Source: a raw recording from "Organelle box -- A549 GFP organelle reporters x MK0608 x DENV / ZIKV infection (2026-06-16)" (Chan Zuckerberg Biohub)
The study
Live A549 human lung adenocarcinoma cells, each well carrying one GFP organelle marker and one mCherry virus reporter, are filmed with or without dengue or Zika virus, and with the viral replication inhibitor MK-0608 or its solvent DMSO.

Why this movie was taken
It is one of 16 fields from well C2 (dengue virus plus DMSO vehicle, no antiviral), for comparison with uninfected and drug-treated wells. Top left: GFP-TOMM20, mitochondrial outer membrane. Top right: label-free phase, one plane. Bottom left: mCherry reporter pAL40, a dengue infection sensor; from general knowledge, not the record, such sensors are anchored in the endoplasmic reticulum and enter the nucleus once the viral protease cuts them. Bottom right: merge, GFP green, mCherry magenta. Spinning-disk confocal, 0.353 µm per pixel. Only 4 frames, at 0, 6, 12 and 18 h after the first; filming began a few hours after virus was added, dose not given. Cells can move, divide or detach unseen between frames. GFP is a maximum projection that may not span the whole cell depth. Contrast is fixed, gamma 0.7; the brightest parts can saturate. No bleaching, drift or focus correction was added. The field was not chosen for what it shows.

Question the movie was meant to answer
In a dengue-exposed, vehicle-treated well, do the sensor's location, the mitochondria and the cells' shape or number change over 18 h, and if so when and in which cells?

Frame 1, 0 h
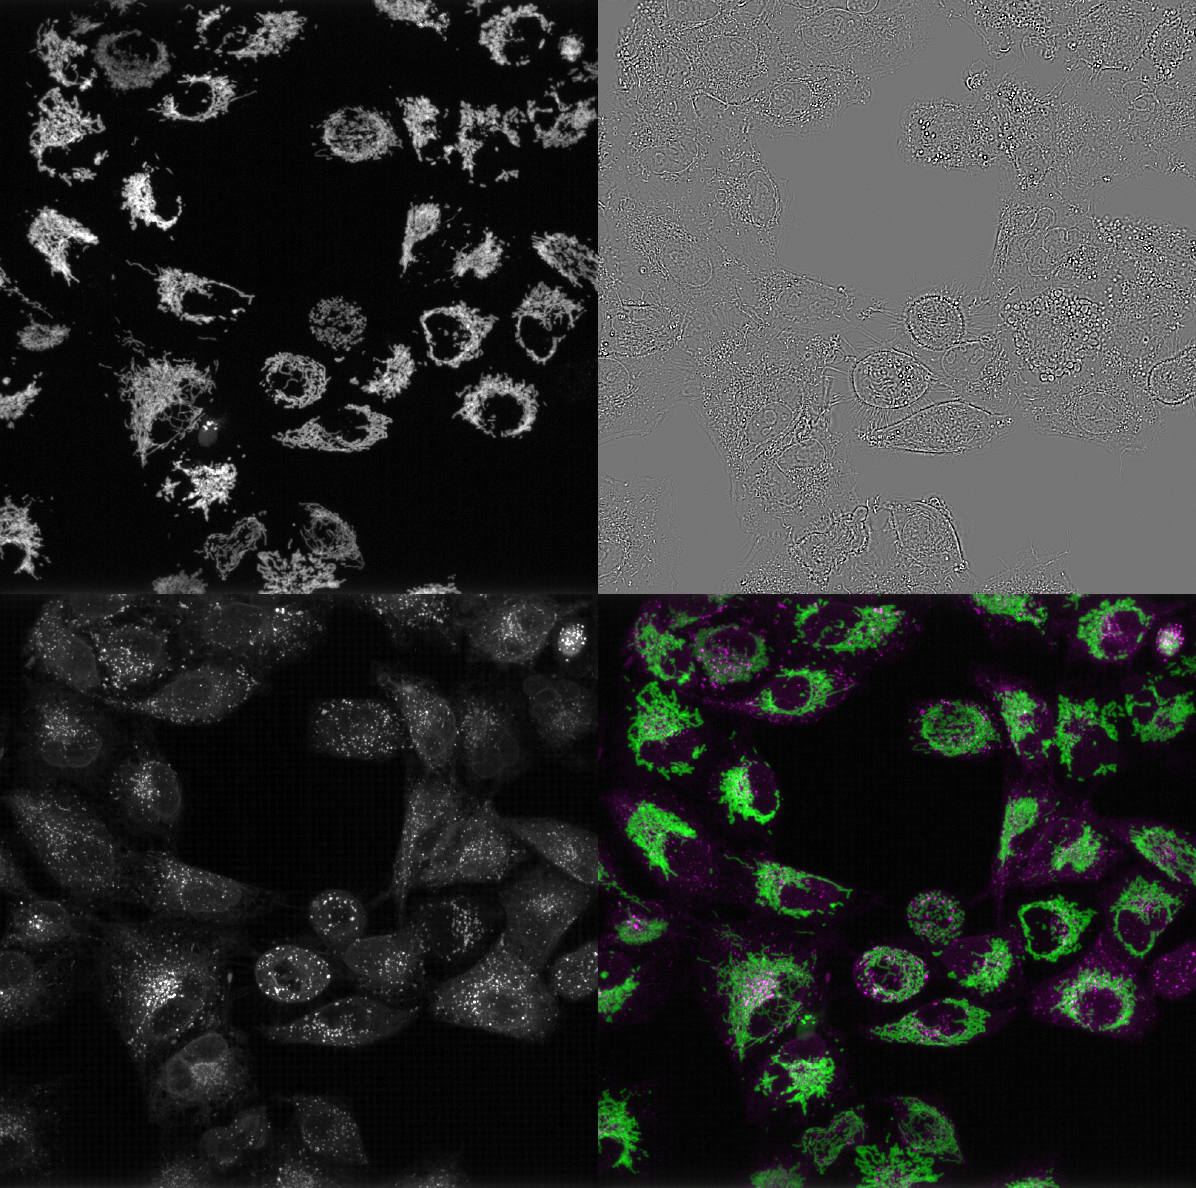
These A549 lung epithelial cells have been exposed to dengue virus for a few hours with no drug to block replication. Dengue enters by endocytosis, its RNA is translated at the endoplasmic reticulum (ER), and the viral protease NS2B-NS3 cuts the polyprotein there. The sensor pAL40 is probably ER-tethered, so cutting should release mCherry into the nucleus. GFP-TOMM20 outlines mitochondria, whose fusion-fission balance and position can shift with infection or stress.

At this point the protease is not detectably active: the sensor lies as a dim cytoplasmic haze, with a faint nuclear rim in some cells as expected for ER membrane, and no nucleus clearly outshines its cytoplasm. Its bright puncta, often clustered beside the nucleus, are probably lysosomes holding degradation-resistant mCherry, though sensor aggregates are possible; they do not by themselves mark infection.

Most cells are spread and keep tubular mitochondrial networks around or to one side of the nucleus. Three cells are rounded. One has thin retraction fibres and short mitochondria scattered throughout, as in mitosis, though poor attachment would look similar; its neighbour's mitochondria still ring a nucleus; the third has sensor but no detectable TOMM20. A few cells are covered in vesicles or blebs in phase, which may mean stress but also occurs in uninfected wells. The sensor's nuclear rim already outlines lobed nuclei in a few spread cells, so that shape precedes any sign of infection.

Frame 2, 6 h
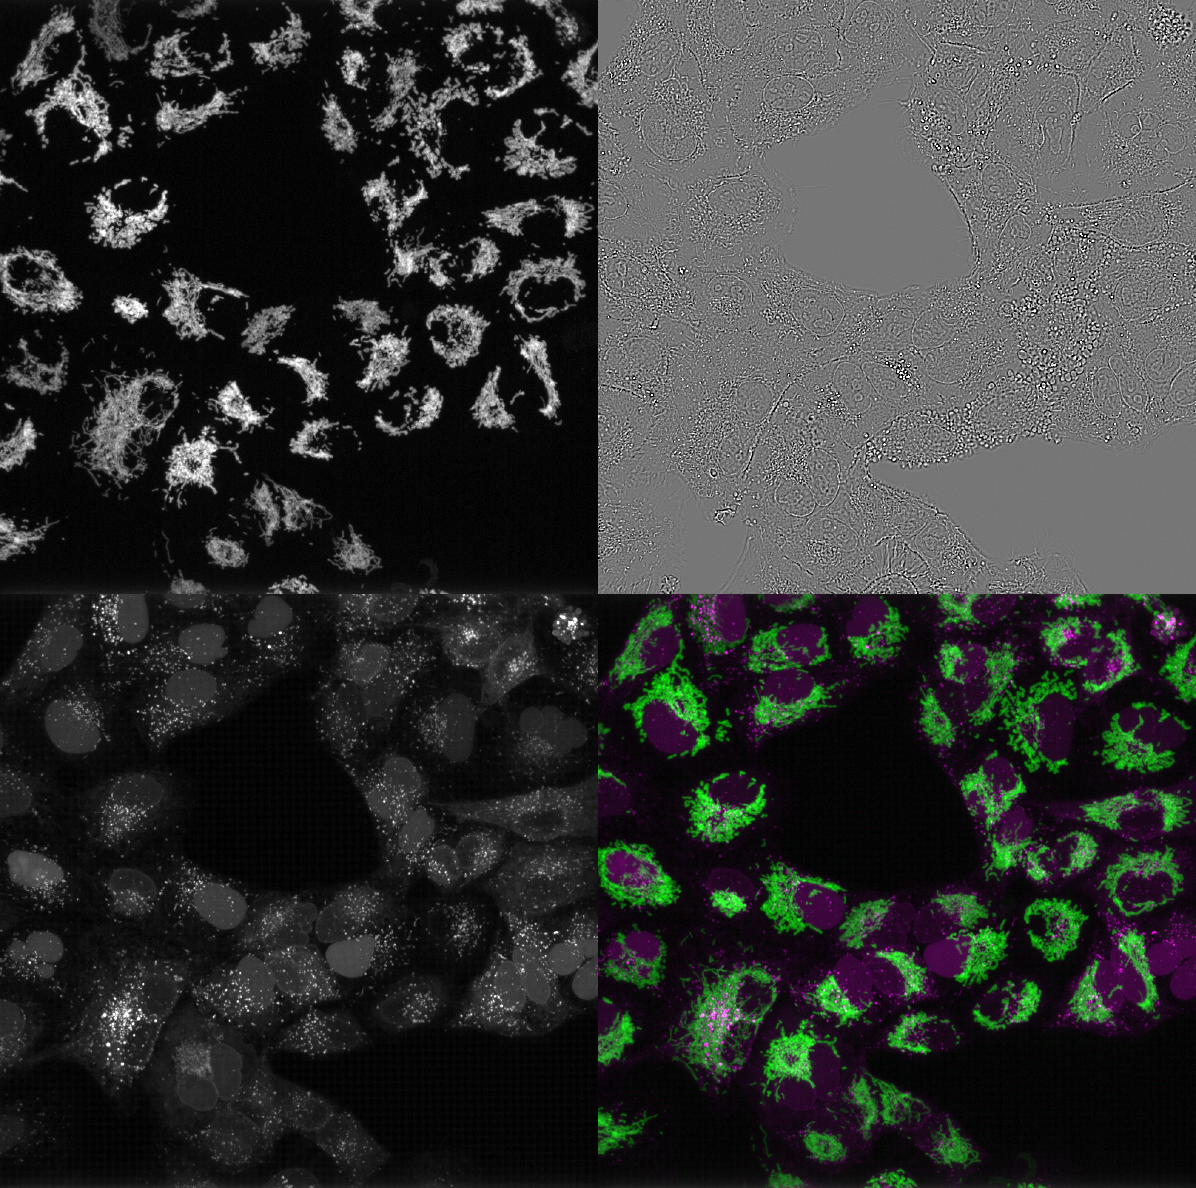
Dengue's protease has probably become active in many of these cells. The sensor now fills numerous nuclei evenly and, in the clearest cases, at about twice the level of the surrounding cytoplasm, as expected if NS2B-NS3 has freed mCherry from the ER for nuclear import. Uninfected wells show no such shift, and a dengue field given MK-0608 shows little by this time, so entry and translation have succeeded here and replication is probably supplying much of the protease. A similar ER-anchored dengue reporter in another cell line began entering nuclei about 8 h after infection (PMC9640912), which fits. Nuclear brightness varies between neighbours, and some cells, such as an elongated one, keep a nucleus darker than its cytoplasm. They may be uninfected, at an earlier stage, or expressing little sensor. The puncta persist in cells with and without nuclear sensor, supporting the view that they do not mark infection.

Most cells with nuclear sensor remain spread, with perinuclear mitochondria that are tubular or mixed with shorter pieces, so cleavage precedes any obvious mitochondrial collapse. The cells also keep growing or spreading, and the central gap loses about a quarter of its area. Spread cells with neighbouring nuclei occupy the places of the rounded cells. The clearest case is the rounded cell without TOMM20, now replaced by two sensor-filled nuclei that also lack it; it has probably divided. Prominent vesicles persist in the cluster, without visible mass detachment.

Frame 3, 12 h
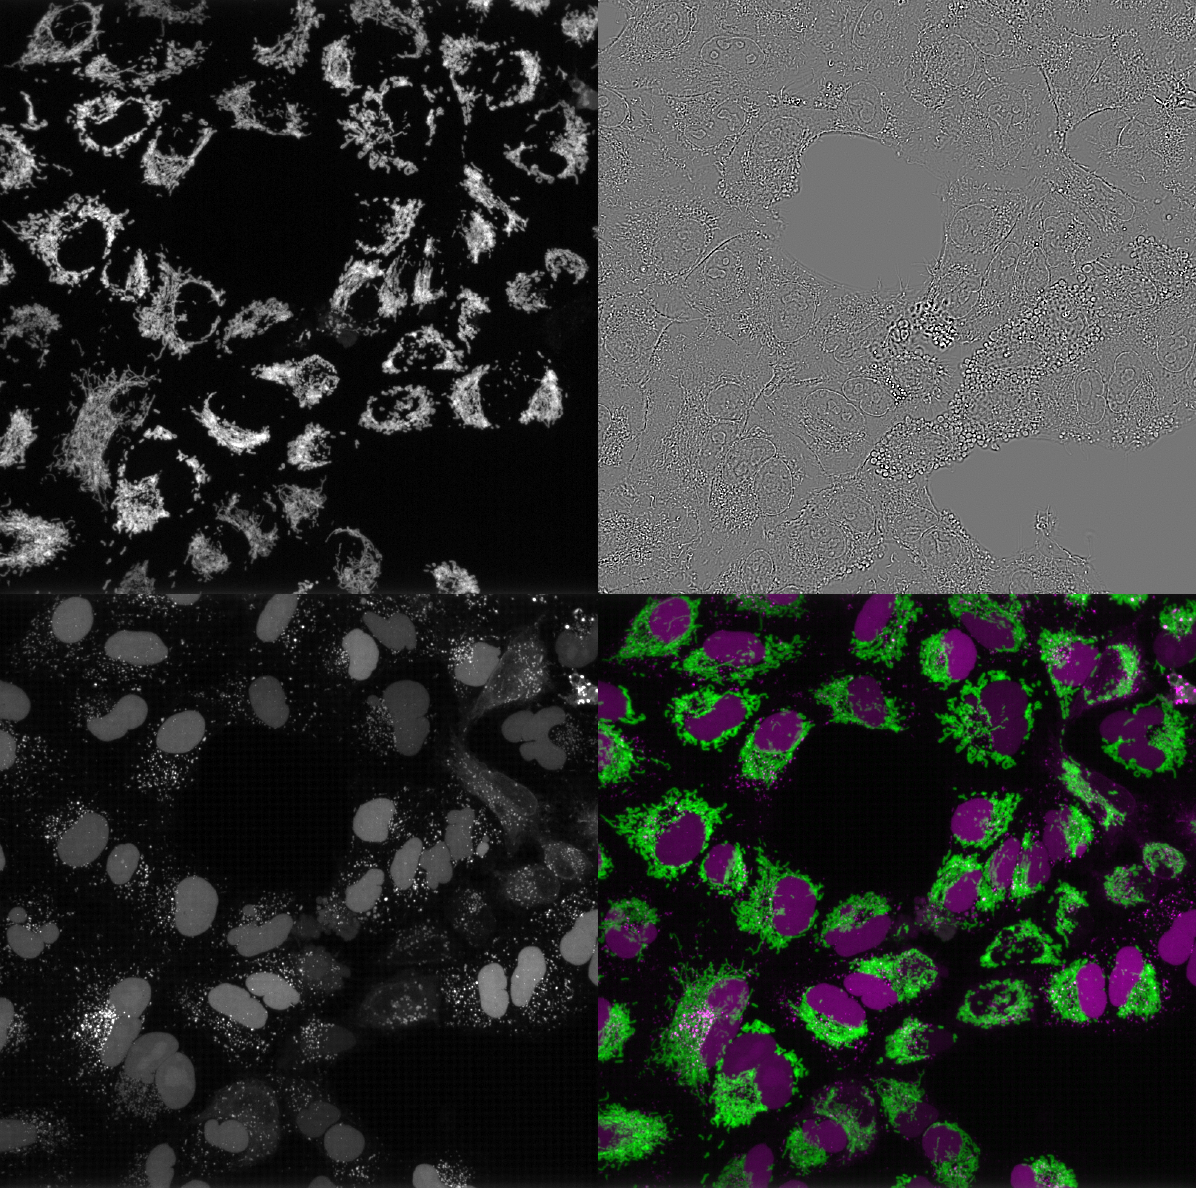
Dengue's protease has now probably cut most of the sensor in most cells. Their nuclei are brighter and sharply outlined, up to seven or eight times their cytoplasm in the clearest cells, while the surrounding haze has faded to little more than puncta. This shift from cytoplasm to nucleus fits continued NS2B-NS3 cleavage and import better than greater sensor expression alone.

A minority still lack strong nuclear sensor: elongated cells at the edge of the field and several in the vesicle-covered cluster. They may be uninfected, resistant or delayed, and some of the vesicle-covered cells carry so little sensor that their state is hard to read. Vesicles covered cells here before any nuclear signal and occur in uninfected wells, so they are unlikely to be a direct consequence of protease activity.

Mitochondria have not collapsed: networks persist around or beside nuclei, long in one large cell and shorter in others, regardless of sensor state. Some sensor-filled nuclei are indented, perhaps by swollen perinuclear ER, but lobed nuclei existed at 0 h and the filled nucleus now simply shows its outline better. The central gap keeps closing, to about half its first area. One cell beside the cluster has become a mass of blebs with faint, diffuse TOMM20, probably dying; its infection status is unclear.

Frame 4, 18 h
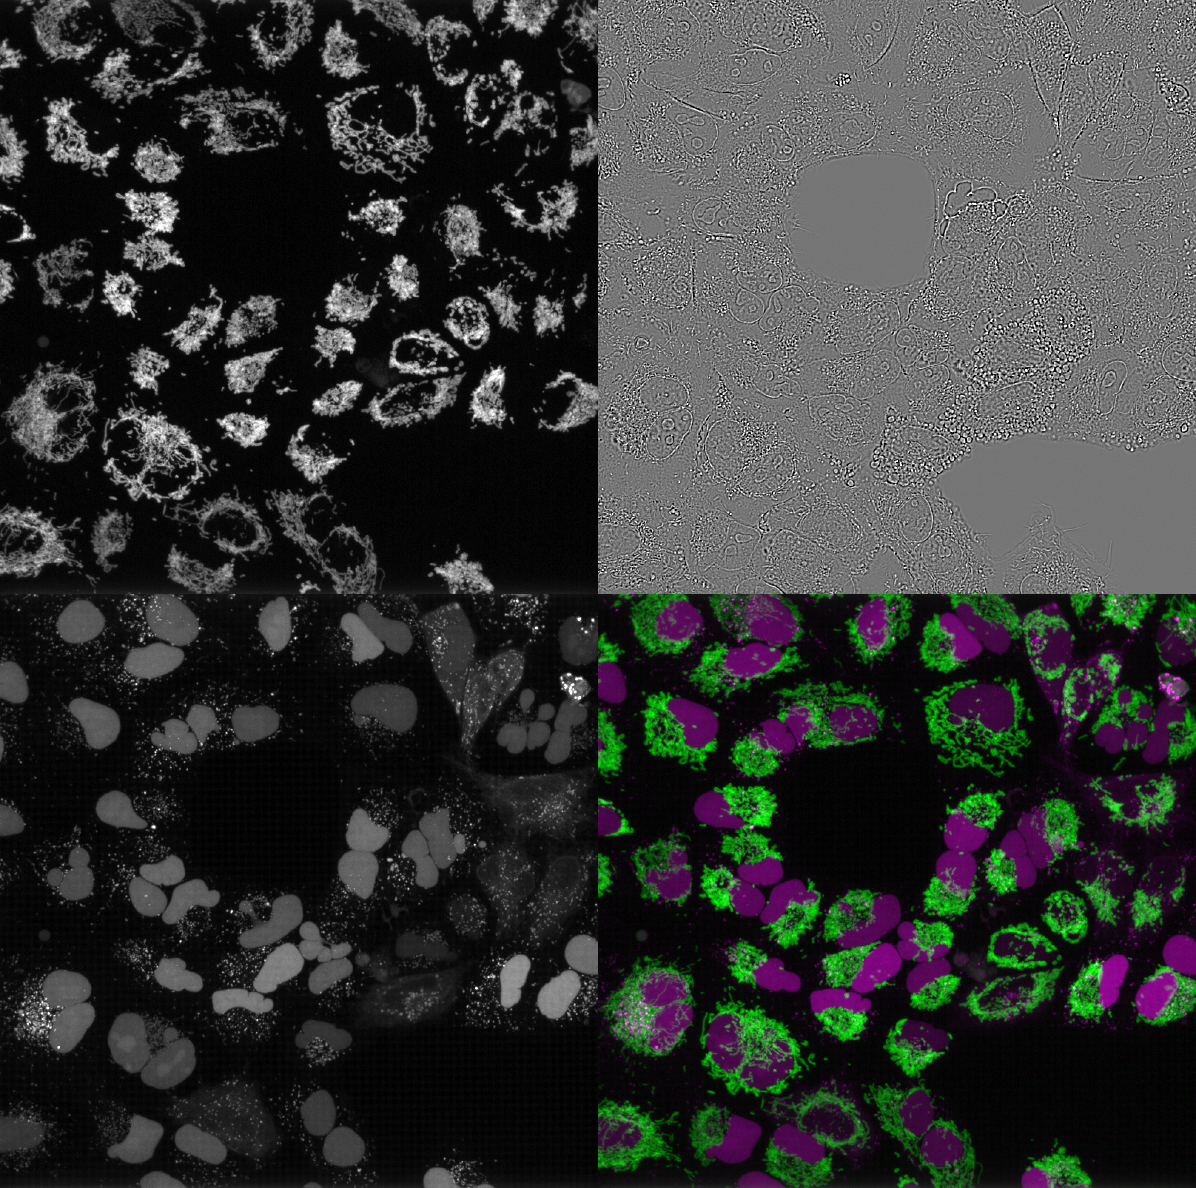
Dengue's protease has kept the sensor nuclear in most cells, but the mitochondria give no clear matching sign of infection. In many sensor-positive cells they form a compact clump on one side, facing a bean-shaped or lobed nucleus. Uninfected A549 cells filmed in parallel carry similar one-sided clumps at every time, and they were already common here at 0 h, so clumping alone does not report dengue. Large sensor-positive cells keep long tubules. Perinuclear ER replication compartments, known in dengue infection elsewhere (PMC10754076), could deepen the nuclear dents, but nothing here labels them. In other A549 work dengue impaired mitochondrial fusion by 24 h (PMC4696832), so this may be too early for a visible effect.

The minority is shrinking slowly. In the vesicle-covered cluster, two cells now hold weak but distinct nuclear sensor, one of them with mitochondria still ringing its nucleus, while a neighbour keeps sensor in the cytoplasm. These cells look delayed or low in sensor rather than uniformly resistant.

More small, often paired nuclei line the gap, which is now less than half its first area. Division or migration could explain this; uninfected fields also become more crowded. The nucleus that was lobed from the start now appears as several separate lobes, perhaps from faulty mitosis.

Cell loss remains slight: where the blebbing cell stood, only faint TOMM20 haze remains nearby, while large blisters appear at the gap's edge.

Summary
Dengue RNA is translated and replicated at the ER, where the viral protease NS2B-NS3 cuts both the viral polyprotein and, probably, the ER-anchored sensor, releasing mCherry to the nucleus. At 0 h the sensor was dim and cytoplasmic, with puncta that are probably lysosomal, and nearly all cells kept mitochondrial networks around or beside the nucleus. By 6 h many nuclei had filled moderately with sensor, so viral protein had probably been made in those cells. By 12 h most nuclei were bright and the cytoplasmic haze had faded, as expected if most of the sensor had been cut. At 18 h this pattern held, and two cells of the vesicle-covered cluster had gained weak nuclear sensor. A minority still held cytoplasmic sensor. Mitochondria did not collapse; compact, one-sided clumps were common at 18 h, but they also occur at 0 h and in uninfected cells. Nuclei became more numerous around a shrinking gap, one cell blebbed and dwindled, and there was no mass detachment.

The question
Sensor location changes clearly: cytoplasmic at 0 h, nuclear in many cells at 6 h and in most at 12 and 18 h, with a persistent minority. Three uninfected fields, with DMSO or MK-0608, keep it cytoplasmic to 18 h, another field of this well repeats the shift, and a dengue field with MK-0608 shows it later and in fewer cells. The shift is therefore attributable to dengue and depends largely on replication. Mitochondria show no change that can be assigned to infection: at 18 h compact clumps are only slightly more frequent than in uninfected fields, which vary nearly as much among themselves. Shape changes modestly: the rounded cells of 0 h are replaced by spread ones at 6 h, and cells near the gap look smaller at 18 h. Number rises, with roughly 33 mitochondrial territories at 0 h and 45 at 18 h, and the gap shrinks from about 3,700 to 1,600 µm². Uninfected fields crowd at least as much, so dengue causes no evident loss here. Six-hour intervals prevent tracking most cells or timing onset, and one field per treated condition cannot give rates.

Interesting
First, neighbouring nuclei with mitochondria on their outer faces appear from 6 h, and a rounded TOMM20-negative cell is replaced by two sensor-filled nuclei that also lack it. Infected cells can probably still divide. The same paired arrangement appears in uninfected wells, so mitochondrial polarity more likely reflects recent division or normal cell polarity than viral ER remodelling. Confidence is moderate; film every 10 minutes and stain for ER and double-stranded RNA.

Second, cells slow to gain nuclear sensor are grouped, and many in one group carry vesicles from early on. Two of these showed nuclear sensor at 18 h, so some are delayed rather than resistant; low sensor expression or interferon could also contribute. Uninfected cells can carry similar vesicles. The cause is uncertain; stain for NS3 and interferon-induced proteins, and block JAK signalling.

Third, one nucleus was already lobed at 0 h, before any nuclear sensor, stayed lobed at 6 and 12 h, and appears as separate lobes at 18 h. Lobed nuclei also occur in uninfected A549 cells, so an earlier faulty mitosis is likelier than viral damage. Confidence is low, since cell identity is inferred from position; image DNA and lamin, and count such nuclei in uninfected wells.

